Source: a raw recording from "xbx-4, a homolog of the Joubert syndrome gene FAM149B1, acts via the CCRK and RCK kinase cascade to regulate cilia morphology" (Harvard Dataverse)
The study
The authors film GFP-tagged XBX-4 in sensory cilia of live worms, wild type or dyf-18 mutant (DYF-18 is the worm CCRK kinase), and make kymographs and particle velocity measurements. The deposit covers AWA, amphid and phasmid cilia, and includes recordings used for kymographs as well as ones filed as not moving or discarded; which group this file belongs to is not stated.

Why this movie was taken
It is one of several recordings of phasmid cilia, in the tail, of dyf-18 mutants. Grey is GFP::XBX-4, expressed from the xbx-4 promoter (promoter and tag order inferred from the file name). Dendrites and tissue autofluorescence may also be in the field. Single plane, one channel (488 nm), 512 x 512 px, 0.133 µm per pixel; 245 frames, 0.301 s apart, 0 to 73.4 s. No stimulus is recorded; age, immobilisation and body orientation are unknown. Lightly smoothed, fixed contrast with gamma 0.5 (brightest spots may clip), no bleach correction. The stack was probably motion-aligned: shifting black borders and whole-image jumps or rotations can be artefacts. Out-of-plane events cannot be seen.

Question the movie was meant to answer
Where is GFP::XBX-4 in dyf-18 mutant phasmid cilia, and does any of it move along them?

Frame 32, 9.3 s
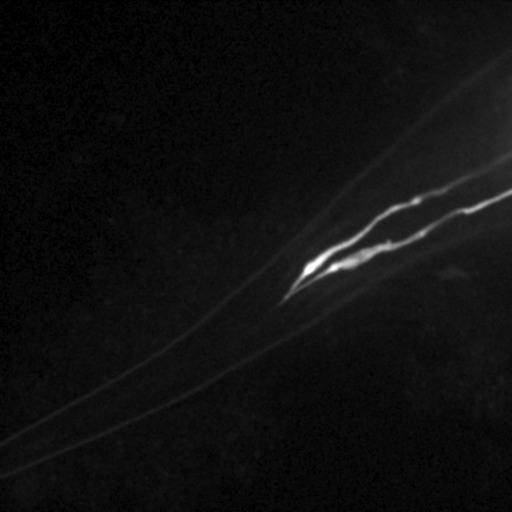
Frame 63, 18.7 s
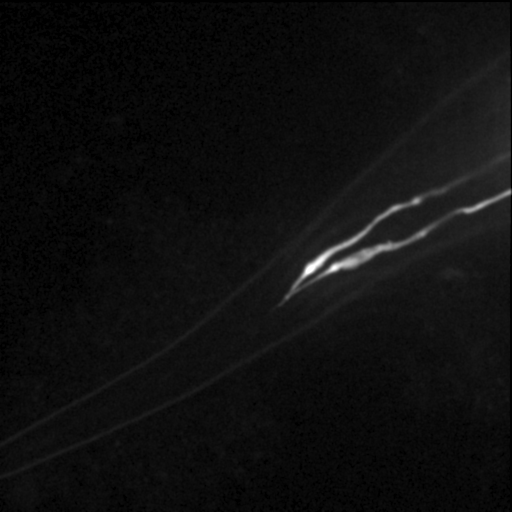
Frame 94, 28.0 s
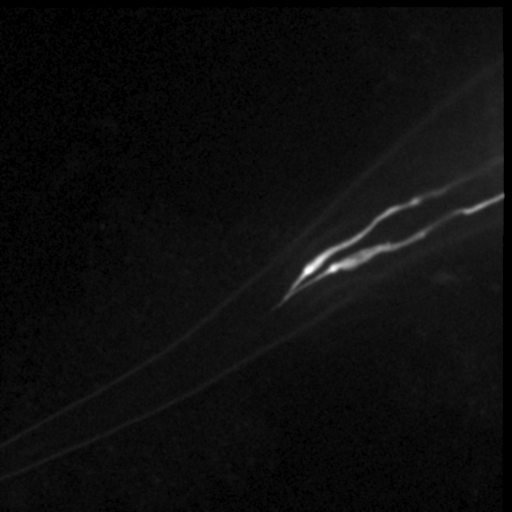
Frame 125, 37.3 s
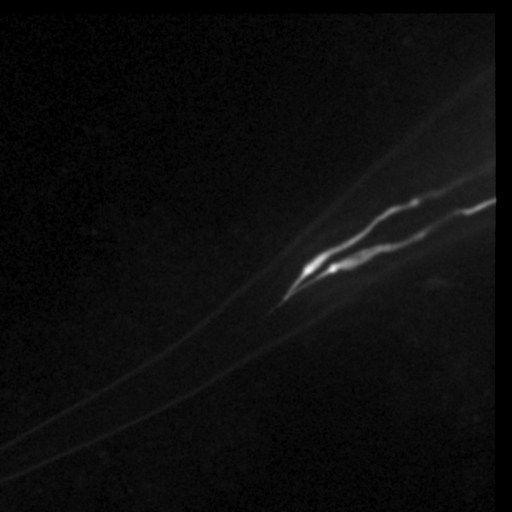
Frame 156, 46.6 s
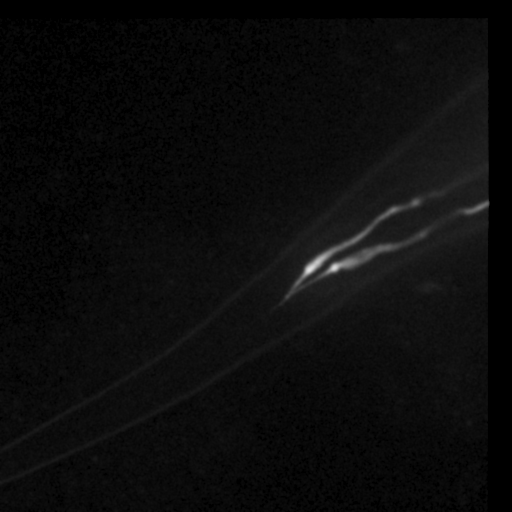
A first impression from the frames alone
GFP::XBX-4 moves outward slowly and repeatedly in dyf-18 mutant cilia. The frame-by-frame notes record about seven outward runs at 0.3-0.45 µm/s, occurring at different times in the two cilia, with patches only 10-15% above steady signal. They are too weak to judge in the contact sheets. Directed, long, one-way runs fit XBX-4 as anterograde IFT cargo that still moves without DYF-18. The first run (3-9 s) came before the tail began creeping, and the tail's later motion is slower, so motion alone is a poor explanation. That kinesin-2 drives them is inference.

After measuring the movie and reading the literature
Joubert-related protein creeps outward in mutant worm cilia
In one worm lacking the kinase DYF-18, faint clusters of the protein XBX-4 travelled repeatedly from base towards tip in both tail cilia in view, at about 0.3-0.4 µm/s; this was clear in only one of the six movies examined.

The question is whether XBX-4, the worm homolog of a Joubert syndrome protein, still travels in cilia when the kinase DYF-18 is missing. What cannot be tested here comes first: there is no motor marker and no moving wild-type recording, so neither the motor nor the effect of dyf-18 on speed can be established.

Movement itself is clear in this recording, in both cilia in view. After removing the steady signal, kymographs show faint streaks running from base towards tip. An automatic threshold finds seven outward events, four in the lower cilium and three in the upper, and none inward; by eye there are up to eleven, at 0.35-0.44 µm/s below and 0.27-0.40 µm/s above. The first reader's range and number were about right.

A test without picked streaks agrees. The lower cilium peaks outward at 0.4 µm/s, about ten times the best inward speed and over four times the shuffled maximum; the upper peaks at 0.28 µm/s, about twice the shuffled maximum. Results survive four normalisations and lack of registration, and are nearly absent in the dendrites. The tail drifts at only about 0.13 µm/s. Processing is therefore an unlikely source. The upper cilium keeps its signal where it is separate from the lower, but there are too few events to say the two are independent.

Several results go the other way. Among five other movies none repeats it clearly and one dyf-18 cilium is borderline; dyf-18_164 shows nothing and dyf-18_165 was unusable. The three wild-type cilia show no outward preference, although synthetic patches of 6% are recovered in them; some of their fluctuations exceed the null in both directions, one of them inward. The deposit includes recordings filed as not moving, so frequency and genotype effects cannot be judged. Fast transport is poorly tested, because common flicker dominates above about 1 µm/s.

Repeated one-way runs inside cilia are best read as anterograde intraflagellar transport. The speed is nearest the slow motor, kinesin-II, which moves cargo at about 0.55 µm/s alone, against 0.77 with both motors and 1.2-1.3 for OSM-3. It is lower still, and differs between cilia, so a slowed OSM-3 or imaging conditions remain open.

Novelty is low. The nearest opened paper, PMC3112216, gives the reference speeds; the deposit record describes this very measurement, with velocities, in dyf-18 cilia, though the paper itself could not be opened. What remains is one confirmed example of what the movie was made to measure.

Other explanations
1. Tail creep or alignment (2%). For: stack aligned; tail drifts about 0.13 µm/s in frames 61-199. Against: shifts after alignment at most 1.25 px; same without registration; dendrites show little; runs are 2-3 times faster than the drift.
2. Averaging, normalisation, bleaching or focus (1%). For: low contrast, running-mean division. Against: four normalisations agree, 0 of 20 shuffles match, no inward events. Temporal averaging cannot create a slope.
3. Optical crosstalk from B producing A's runs (5%, A only). For: the cilia converge. Against: A's separate stretch keeps the signal at a different speed. The A-B correlation is inconclusive: maximum |r| 0.49, phase-randomised p=0.48, so too few events to claim independence or coupling.
4. OSM-3 or mixed motors slowed by mutation, temperature, anaesthetic or imaging (about 40%). For: conditions unknown; speed below in vivo kinesin-II. Against: nothing in this movie.
5. Diffusion pulses from the base (2%). Against: near-constant speed in B (0.37 proximal, 0.41 distal).

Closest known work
Nearest opened: the deposit record of PMC8692433: same protein, genotype, cilia and measurement; its values were not readable. The paper itself did not open.
Nearest opened paper: PMC3112216 (passages): anterograde speeds of an IFT-dynein marker, kinesin-II alone 0.55, both motors 0.77, OSM-3 1.2-1.3 µm/s. Same kind of transport; no XBX-4 or dyf-18. What is left over it is a slow XBX-4 speed in a dyf-18 animal, which the source probably already quantifies.
PMC7018031 (passages): kinesin-II 0.33-0.40 µm/s in vitro, about 0.5 in vivo.
PMC11043347 (passages): entry of motors and cargo into phasmid cilia; no XBX-4 or dyf-18 in passages read.
PMC9391949 (passages): dyf-18/dyf-5 cilia length; no XBX-4 transport in passages read.
PMC13126320 (passages): xbx-4 behaviour.
Not opened: Burghoorn 2007, PMC1855366, whose title says DYF-5 mutation affects docking and undocking of kinesin-2 motors and reduces their speed; Yi 2018, whose title says MAK and CCRK kinases regulate kinesin-2 motility in worm cilia (both titles).

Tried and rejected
Rejected as causes: drift and registration, normalisation, bleaching correction and line width, block and frame shuffles, saturation. Inward runs: 0 automatic events in either cilium. Failed or inconclusive: a wild-type speed comparison (no moving recording); independence of the two cilia, an earlier claim that I withdraw; recovery of weak synthetic patches in dyf-18_146 lower. After 60 s the energy in B is higher (80.6) but so is the null (70.3), so it is not used. The unsmoothed stack was not available.

